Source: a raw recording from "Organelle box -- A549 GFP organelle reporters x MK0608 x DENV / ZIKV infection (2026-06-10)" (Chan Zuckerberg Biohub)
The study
Live human A549 lung adenocarcinoma cells carrying a GFP organelle marker and an mCherry virus reporter are filmed with or without dengue or Zika virus, in DMSO (vehicle) or MK-0608, an inhibitor of viral genome replication.

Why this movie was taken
It is one of 16 fields from well C5, Zika virus with DMSO; other wells with this marker are uninfected and/or given 30 uM MK-0608. Nobody chose it for what it shows. Top left: TOMM20-GFP (mitochondrial outer membrane), maximum projection that may not span the whole cell depth. Top right: label-free phase, one plane. Bottom left: mCherry pAL17, a ZIKV translocation sensor; from general knowledge, not the record, such sensors are anchored in the endoplasmic reticulum and enter the nucleus if cut by viral protease. Bottom right: merge, GFP green, mCherry magenta. Spinning-disk confocal, 0.352 µm per pixel, gamma 0.7, fixed contrast; the brightest parts can saturate. Four frames, at 0, 6, 12 and 18 h after the first; filming began a few hours after virus was added, dose not given. Cells can move, divide or detach unseen between frames. No bleaching, drift or focus correction.

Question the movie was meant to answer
Do the distribution of the virus sensor and the form of the mitochondria change over 18 h in the Zika-exposed, vehicle-treated well, and if so, how and when?

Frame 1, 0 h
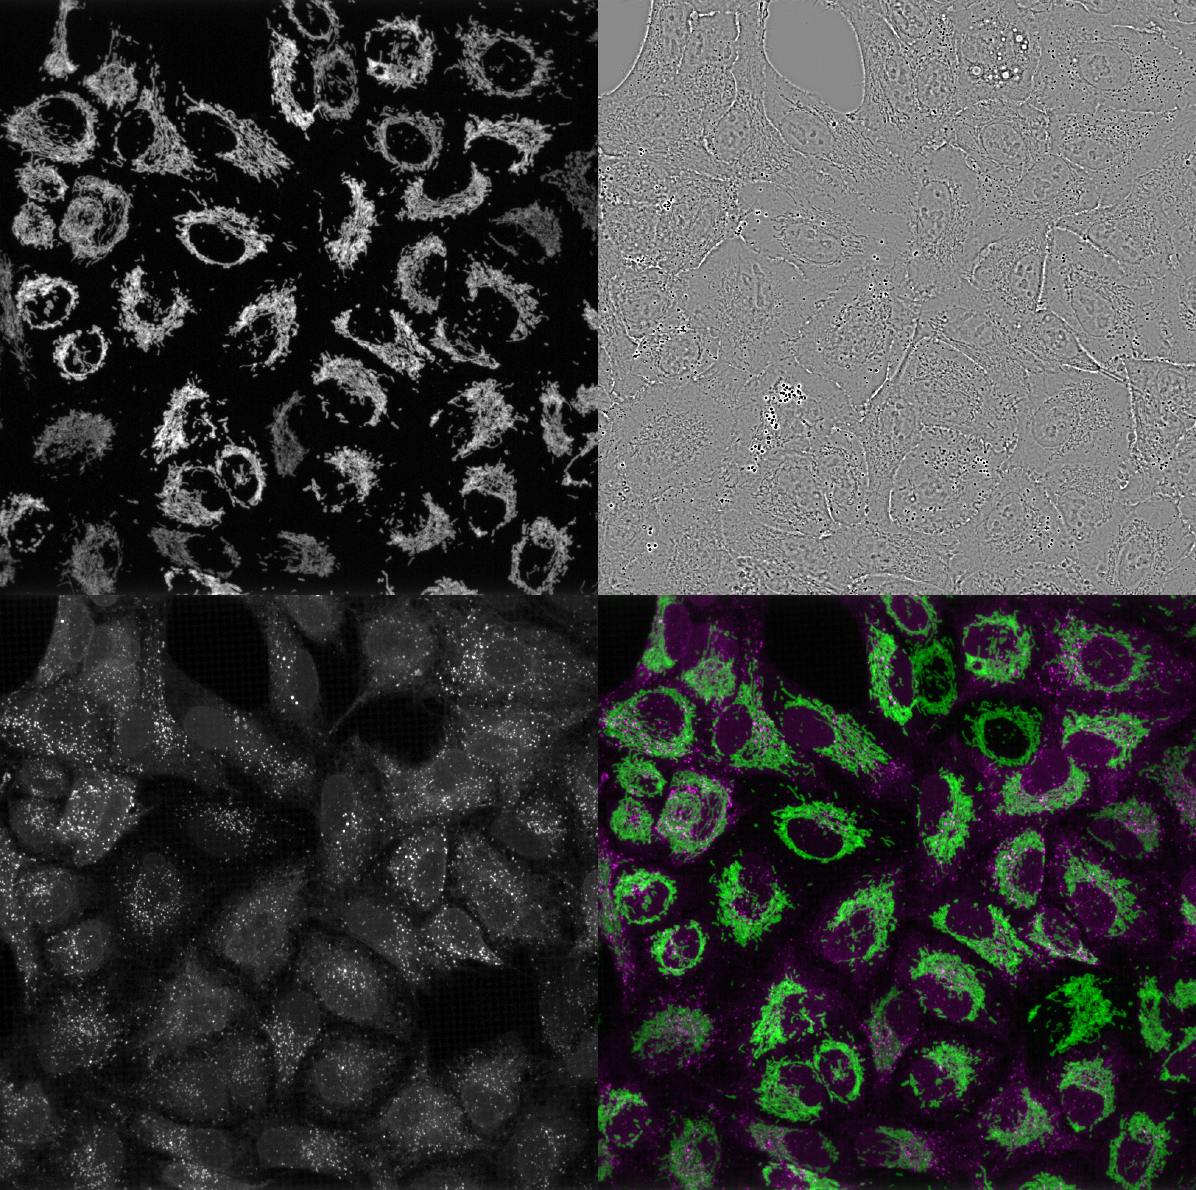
These A549 cells form a nearly confluent epithelial sheet in which each cell's mitochondria, outlined by TOMM20-GFP, make ATP and also carry MAVS, the adaptor that relays RNA-sensing signals to interferon. Zika virus replicates on remodelled ER membranes, where its NS2B-3 protease cuts the viral polyprotein. If pAL17 works like similar sensors, that protease would also free mCherry from the ER to enter the nucleus, so nuclear gain would report viral protein production. In other work flaviviruses have been reported to alter mitochondrial fusion and fission; with no inhibitor here, replication is free to proceed.

A few hours after virus was added, most cells look healthy: they are spread and flat, with nucleoli visible in phase. Their mitochondria are mostly thread-like and densely packed around the nucleus, often as a crescent on one side, with shorter pieces toward the periphery. The sensor lies in a diffuse cytoplasmic haze and many perinuclear puncta, possibly lysosomes or aggregates. Several nuclei already match or slightly exceed their cytoplasm, but none stands out strongly, so this is a baseline, not evidence of cleavage. A few cells have mitochondria but almost no sensor and cannot report infection. One cell near the upper edge holds large vacuoles, a stress sign of unknown cause.

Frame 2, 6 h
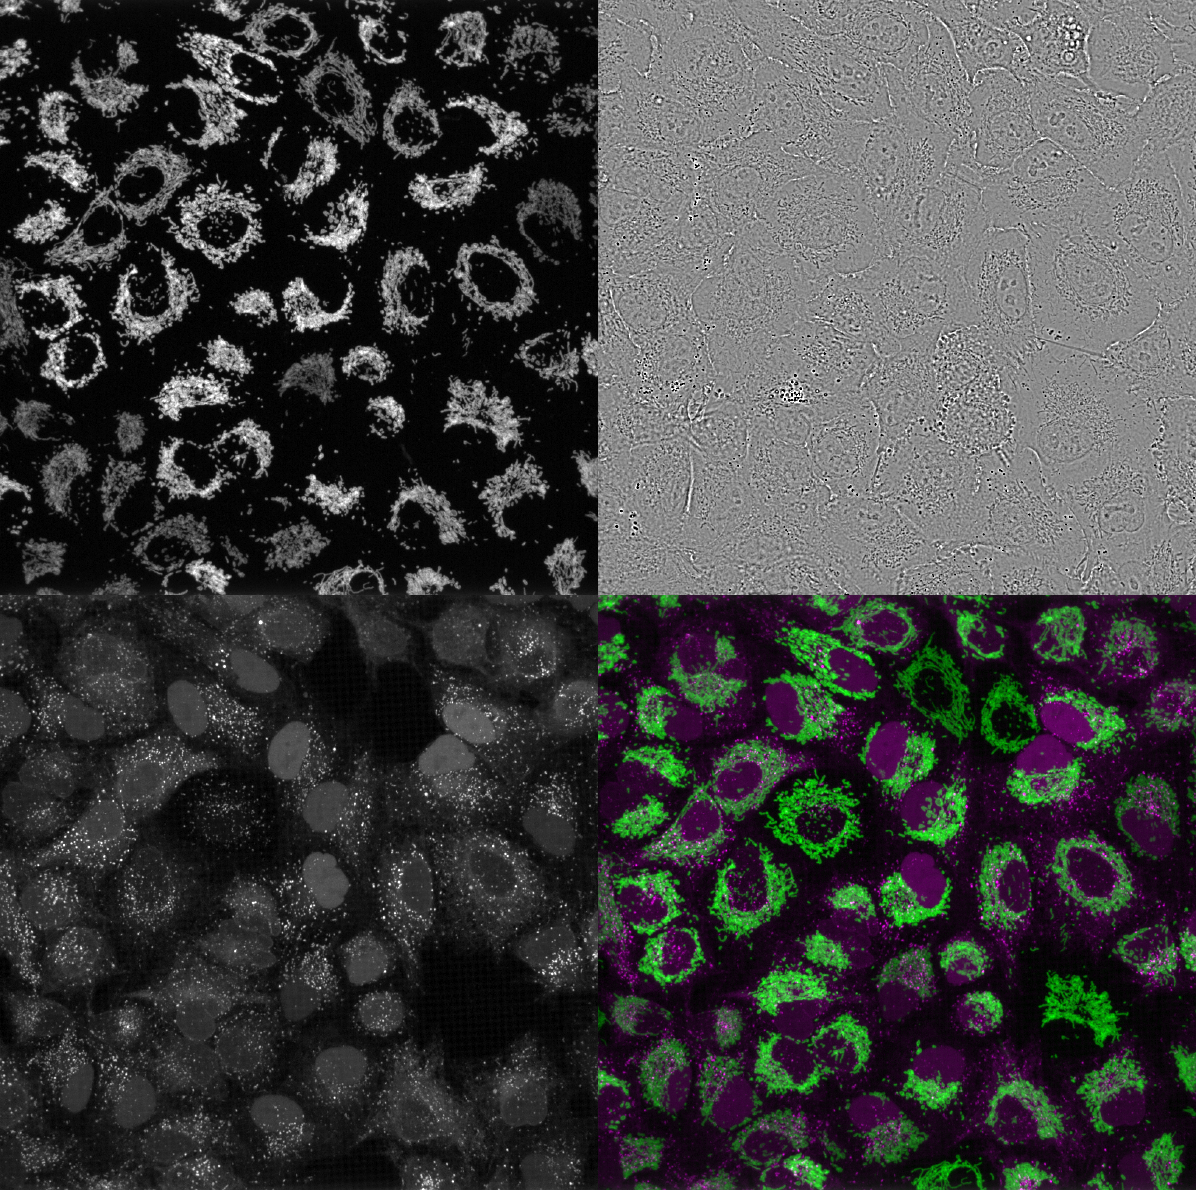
Viral protease now appears to be active in a substantial minority of cells. Their nuclei have filled with mCherry: about a quarter of the nuclei that can be outlined are more than three times brighter than the cytoplasm around them, against none at 0 h, which fits NS2B-3 cutting pAL17 loose from the ER. Neighbouring cells with little nuclear gain suggest that infection is asynchronous or patchy. Uninfected and MK-0608 fields show at most one such nucleus each at this time, which favours a viral cause.

Mitochondria have begun to change in some cells, becoming shorter and plumper, so fission may be starting to outpace fusion, perhaps with some swelling. Across the field the shift is small, and uninfected cells also hold short pieces and compact perinuclear clusters, so form alone does not mark an infected cell. Crescents beside the nucleus were already common at 0 h and need no viral cause. One cell with very little sensor has short mitochondria while others keep threads, so the order of the two changes is unresolved.

Two adjacent nuclei left of centre are already deeply lobed while their sensor is still mainly outside them, so this deformation precedes visible nuclear gain there. A vacuolated cell near the upper edge also lacks clear nuclear gain. The sheet has closed its upper gap, with no widespread cell death. Two small neighbouring cells look coarsely granular, either recent daughters or stressed cells.

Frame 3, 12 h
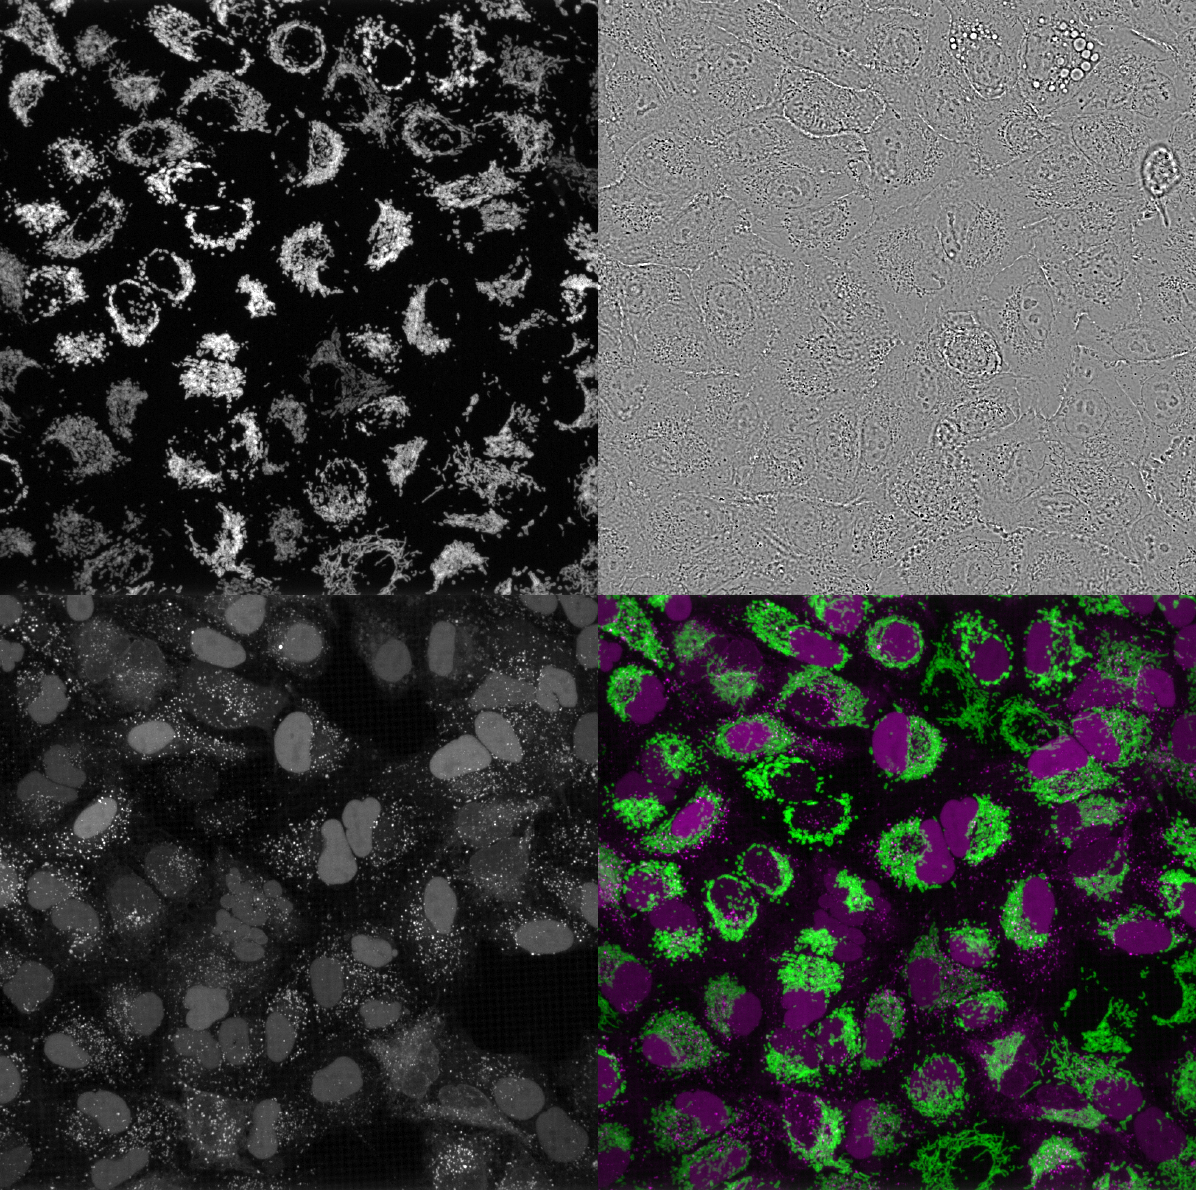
Protease activity has apparently spread through the sheet and probably risen within cells. About two-thirds of the nuclei that can be outlined are now more than three times brighter than their cytoplasm, and the brightest exceed those at 6 h, as expected if cleaved mCherry keeps accumulating. Dim nuclei remain, so infection still looks asynchronous.

More mitochondria are now short, plump rods and beads, often massed on one side of a bright nucleus. Several such nuclei are indented. One flattened nucleus faces a mitochondrial mass with a hollow, and a haze of sensor remains in that hollow while the cytoplasm outside is nearly empty. If uncut sensor marks ER, membrane is concentrated there; in other work Zika gathers ER into a perinuclear replication compartment (PMC10754076), and such a compartment may press on the nucleus here. The two adjacent nuclei that were folded at 6 h are now sensor-positive and divided into many lobes.

The longest threads persist in a cell near the lower edge with almost no sensor. Two neighbouring low-sensor cells have beaded mitochondria, and their nuclei hold a faint sensor signal above the cytoplasm, so they may be infected but weakly reporting.

Two cells near the upper edge now carry large vacuoles, the biggest nearly 5 µm across, with sensor-positive nuclei and beaded mitochondria. Zika-induced ER vacuolation is possible, although vacuoles were present at 0 h. One cell has rounded up, perhaps dying, but most stay attached.

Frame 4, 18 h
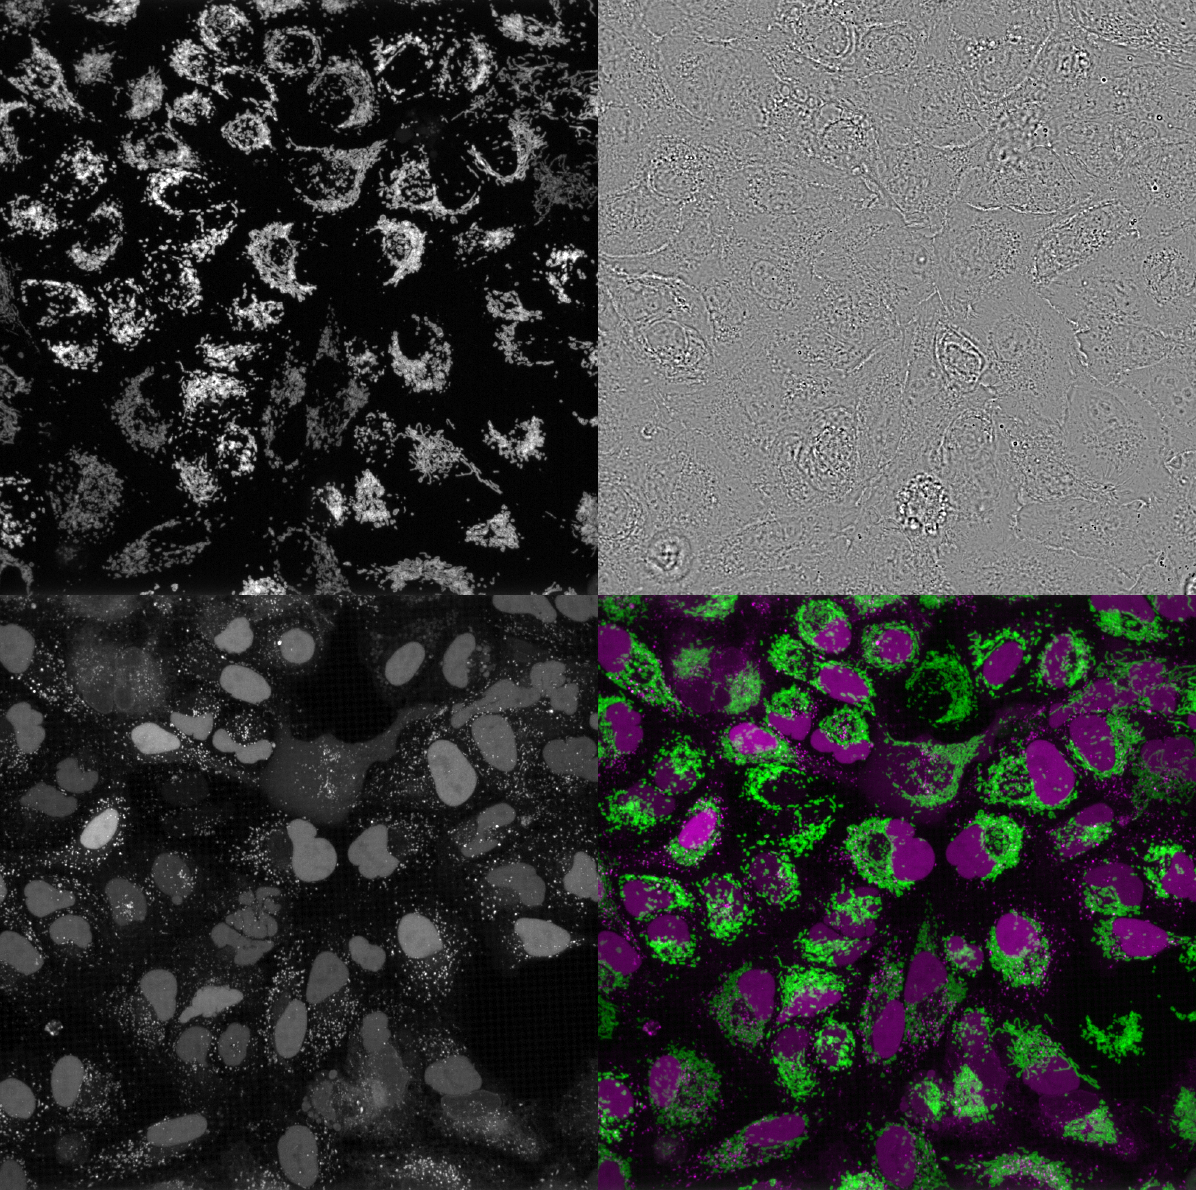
Protease activity has probably kept rising in cells already affected while reaching a few more. About three-quarters of the nuclei that can be outlined are now more than three times brighter than their cytoplasm. Most nuclei that can be matched with 12 h have brightened, typically by about a third, while the surrounding cytoplasm has dimmed further, so the sensor is still moving rather than simply being made faster. A few cells, including a pair near the upper left, still keep it in the cytoplasm and nuclear rim, so they have probably not cut it. One broad cell is evenly filled and cannot be classed.

Beside the nucleus, in at least two cells, mitochondria now ring a hollow that faces a notched nucleus. A faint patch of sensor fills each hollow while most of the surrounding cytoplasm is nearly empty. This strengthens the idea that remodelled ER occupies the space and pushes both organelles aside; in other human cells Zika gathers ER into a ring-shaped compartment next to the nucleus (PMC13517270). A separate ER marker is still needed.

Mitochondria remain mostly short, more scattered in some cells, but fragmentation is not universal. A cell with a bright nucleus near the upper right keeps long threads, so protease activity alone does not predict mitochondrial form.

Two cells with sensor-positive nuclei remain where the vacuolated pair was. The largest vacuoles are no longer visible, but small ones persist beside clusters of round, faintly sensor-positive bodies, so the vacuoles have probably shrunk or been remodelled rather than cleared. A few cells are rounded or coarsely granular, but most stay attached.

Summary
Zika virus replicates on remodelled ER. If pAL17 works like similar sensors, the viral protease cuts it off the ER and mCherry enters the nucleus. At 0 h, a few hours after virus was added, the A549 cells are spread, mitochondria are mostly thread-like, and the sensor lies in cytoplasmic haze and puncta. The share of outlined nuclei more than three times brighter than their cytoplasm rises from none at 0 h to about a quarter at 6 h, two-thirds at 12 h and three-quarters at 18 h. Nuclei keep brightening to 18 h while the cytoplasm dims, which fits relocation of the sensor better than a general rise in expression. A few cells still keep it cytoplasmic. From 6 h some mitochondria are shorter and plumper, and by 12–18 h many are rods and beads, often massed on one side of the nucleus. Nuclei become indented, and at 12–18 h a few face a hollow ringed by mitochondria that retains sensor haze, probably remodelled ER. Most cells stay attached, so changes in organelle organisation precede any widespread death.

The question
Largely answered for the sensor, partly for mitochondria. The sensor moves from cytoplasm to nucleus in a minority of cells by 6 h and most by 12 h, and the shift strengthens at 18 h. Two uninfected vehicle fields show no such rise over 18 h. Two Zika fields with MK-0608 show it in only about a quarter to a third of nuclei, and only at 18 h, so it very probably reports infection, delayed or reduced when replication is inhibited. A second field of this well shows the same shift but later, with almost no strong nuclei at 6 h. Mitochondria shorten and thicken gradually and unevenly. The average shift is modest, and the plumpness and beads at 12–18 h are more marked than in the uninfected or MK-0608 fields, although those also contain short pieces and clusters. Some cells keep threads, including one with a sensor-positive nucleus at 18 h. Six-hour gaps hide which change comes first, and only one well per condition was compared.

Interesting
1. Indented nuclei face mitochondria-ringed hollows (12 h, clearest at 18 h), and sensor haze persists in these hollows after most of the cytoplasm has lost it. A perinuclear viral replication compartment made of ER may push both organelles aside. The shape is clear and the cause likely but unproven. Test: label ER, dsRNA and NS3, then use correlative electron microscopy, with MK-0608 as control.

2. Two adjacent nuclei left of centre are folded at 6 h, before they visibly gain sensor, and are split into many sensor-positive lobes at 12 and 18 h. Several lobed nuclei also appear in another field of the same well, while the uninfected and MK-0608 fields show only occasional ones, so deformation linked to infection is plausible; failed mitosis or cell fusion could also explain it. Persistence argues against rapid apoptotic break-up. Confidence is low to moderate. Test: film a histone and membrane marker every few minutes.

3. Cells with little sensor also develop short or beaded mitochondria, at 6–18 h. Two neighbouring ones have faintly sensor-positive nuclei, so they may be infected but weakly reporting; others may respond to neighbours' interferon, or be stressed by culture or illumination. The form is clear, the cause unknown. Test: stain these cells for viral antigen, block interferon signalling with a JAK inhibitor, and compare unilluminated fields.

